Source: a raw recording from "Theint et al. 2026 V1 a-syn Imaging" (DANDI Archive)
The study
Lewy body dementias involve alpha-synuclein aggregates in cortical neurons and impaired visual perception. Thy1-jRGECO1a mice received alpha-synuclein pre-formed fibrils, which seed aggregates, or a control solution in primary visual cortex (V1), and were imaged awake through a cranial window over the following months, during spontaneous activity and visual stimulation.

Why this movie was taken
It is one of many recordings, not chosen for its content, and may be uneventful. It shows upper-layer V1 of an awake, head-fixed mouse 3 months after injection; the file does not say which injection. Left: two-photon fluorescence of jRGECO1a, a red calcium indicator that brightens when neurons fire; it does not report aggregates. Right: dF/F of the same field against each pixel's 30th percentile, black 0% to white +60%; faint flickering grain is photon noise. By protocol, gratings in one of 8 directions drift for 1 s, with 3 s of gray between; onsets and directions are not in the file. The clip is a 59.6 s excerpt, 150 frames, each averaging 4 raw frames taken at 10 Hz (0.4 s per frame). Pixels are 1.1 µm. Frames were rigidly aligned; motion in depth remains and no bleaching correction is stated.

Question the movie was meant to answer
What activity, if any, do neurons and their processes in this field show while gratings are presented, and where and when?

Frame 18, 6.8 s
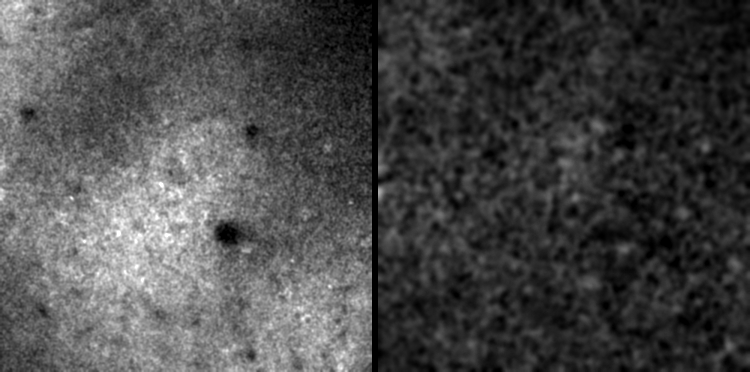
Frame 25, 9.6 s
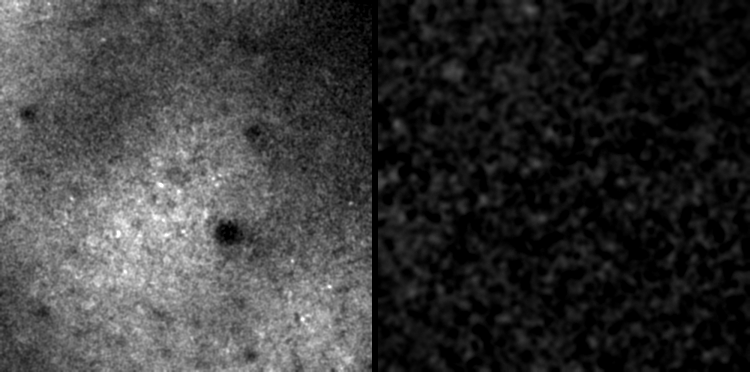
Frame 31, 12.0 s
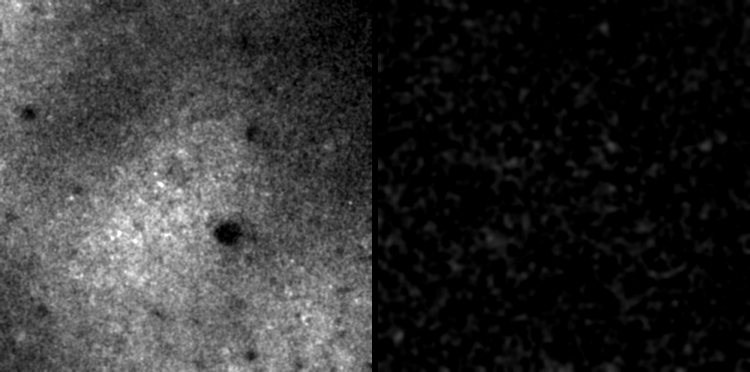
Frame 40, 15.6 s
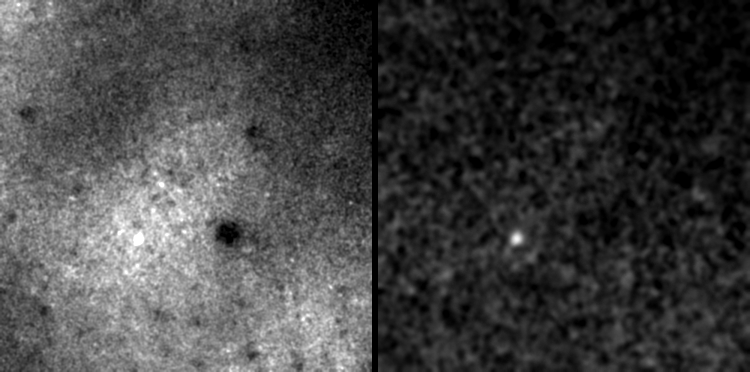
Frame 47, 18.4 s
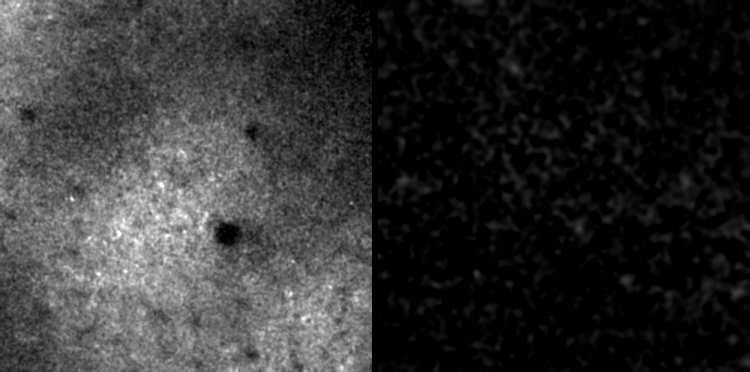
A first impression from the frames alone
The right-edge neuron flares at nearly the same point of the 4 s cycle each time. The noted flares are at 4.8, 8.8, 17.2, 32.8 and 52.8 s. Folded at 4 s, these fall at phases 0.8, 0.8, 1.2, 0.8 and 0.8 s. The spots at 4.8 and 16.8 s lie in the same place in the frames; the identity of the others rests on the notes. The summary says single-cell flares were not clearly locked to the cycle, and this cell may be an exception. A V1 pyramidal cell driven at a fixed latency by some gratings but not others would give this pattern. It was picked after the fact from several cells, and neuropil contamination at this phase could contribute.

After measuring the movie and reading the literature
One spot flashes once per visual-stimulus cycle
While a mouse watched moving stripes that by protocol came every 4 seconds, one small spot in its visual cortex lit up briefly at the same moment in 13 of 15 cycles, apparently whatever the stripes' direction; whether it marks the start or the end of the stripes cannot be told because their timing was not recorded.

First, what could not be tested: grating onsets and directions are not logged, the full 10 Hz recording is unavailable, and the injection is unknown. Cause is therefore inferred.

What is seen: one spot near the right border, about 11 x 8 um, brightens at phase 0.8 s of a 4 s cycle in 13 of 15 cycles. All five flares that the reader noted come from this spot, and several weaker ones were missed. After division by the local surround the mean rise is 16%, falling to 5% in the next frame. A search of the whole field allows for picking one cell afterwards: fold statistic 17.9 against a chance maximum of about 5.0, and no random patch of 2968 exceeds 4.7. Averaging and excerpting blur timing and limit the count, but cannot create a local rhythm. In-plane motion, neuropil and a depth proxy do not follow the spot, although one dark flank dips in the same bin for unknown reasons.

Visual drive is likely: locking appears clearly in two of three other grating movies, with one weak site in the third, and in neither of two spontaneous movies.

The reader proposed that some gratings drive it and others do not. That part is not supported. Locked sites in two other movies repeat their strength every eight cycles (+0.38 over 38 sites, +0.41 over 17), as direction tuning in a fixed order would give. This spot does not (-0.25), and all of its first eight cycles respond. The test rests on seven pairs and assumes the same fixed order here. The matched spot in the sister movie is less regular and may be partly tuned.

Onset or offset remains open. In the same mouse's other grating movie, 13 of 17 locked sites are active for about 1.2 s and 4 of 17 flash as those fall silent; the predicted position of our spot is among the four. Random points reach that strength about 1.75% of the time. Against this, local registration failed, the response there is weaker (about 8 of 15 cycles), two of five candidate shifts give no lock, tracked sister cells are not strongly locked here, and the second hump of field brightness is not significant. I hold offset and onset about equally likely.

The nearest opened paper, PMC6181368, establishes grating responses in anesthetised Thy1-jRGECO1a V1. What remains new is one brief, direction-tolerant example in an awake mouse. The source preprint could not be opened. This is an ordinary kind of visual response, well measured, not a disease sign.

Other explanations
1. Onset transient (~45%, equal to offset): a grating starting near 0.6 s gives the same trace. FOR: sharp single peak. AGAINST: late timing of the matched sister-movie site, only if it is the same cell.
2. Tuned pyramidal cell responding to some directions (reader; ~15-20%, overlaps): FOR: variable amplitude; sister-movie irregularity. AGAINST: 13 of 15 cycles, 8 of first 8, no lag-8 repeat where other sites show one.
3. Neuropil (<3%): annulus rises 2.2% at that phase and is divided out; correlation with the field 0.10.
4. Motion (<5%): local phase-mean in-plane shifts <=0.07 px; depth proxy (similarity to mean image) shows little phase effect, F=2.0, correlation with the spot -0.01; adjacent dark hole F=0.7. AGAINST my reading: a dark flank at lower right dips 4.7% in the same bin (F=3.5), unexplained.
5. Noise plus selection (<1%): checks.
6. Screen-light leak (<1%): would not be a 10 px spot.
7. Stimulus-locked movement or arousal (~5%): no behaviour record, untestable.
8. Dendrite or boutons rather than soma (~30%, compatible with the main explanation).

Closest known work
PMC6181368 (opened, passages), nearest: Thy1-jRGECO1a mice, V1 layer 2/3, gratings in 8 directions; subsets tuned, most responsive neurons modulated at the 1 Hz grating frequency. Same: indicator, area, stimulus type. Differs: anesthetised; passages seen describe no brief once-per-cycle cell in V1; OFF responses there are retinal. Left as new: only one example of a brief, direction-tolerant, possibly offset response in an awake mouse.
PMC7092962 (opened, passages): about half of superficial layer 2/3 cells respond to gratings; selectivity is greater in stronger responders. A sparse, weak, poorly selective responder fits. No offset timing in passages seen.
PMC10849505 (opened, passages): V1 layer 2/3 timing with gray intervals; learned 250 ms sequences.
PMC8643497 (opened, passages): alpha-synuclein fibril seeding, whisking-related activity in S1; different area and stimulus.
PMC9072422 (search abstract only): ON/OFF domains in mouse V1; luminance polarity, not grating offset.

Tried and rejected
Rejected by measurement: in-plane motion, neuropil, whole-field flicker, selection, wrong period, depth proxy. Fixed-order direction tuning: not seen, and the control finds it elsewhere.
Went against my reading: raw-frame timing does not align phases across recordings (38.5 main, 12.5 sister), so onsets cannot be inferred. Local anatomical registration of the spot failed (match 0.45-0.34, inconsistent shifts). Of five candidate patch shifts, three give F 6.2, 6.1, 4.3 in the late bin and two give 2.5 and 2.9; about 1.75% of random sister-movie points reach F>=6. Sister cells tracked back to the main field are not strongly locked (6 of 6, F 1.4-4.1), suggesting a different depth. One of 4 late sites changed peak bin between odd and even cycles.
Processing: 4-frame averaging makes each cycle exactly 10 bins and blurs timing to 0.4 s, but cannot create a local 4 s rhythm; the per-pixel percentile baseline is constant in time and the effect is in the fluorescence panel too; one focal plane, no projection. The excerpt limits the count to 15 cycles. Saturation 0.05%; no repeated consecutive frames.

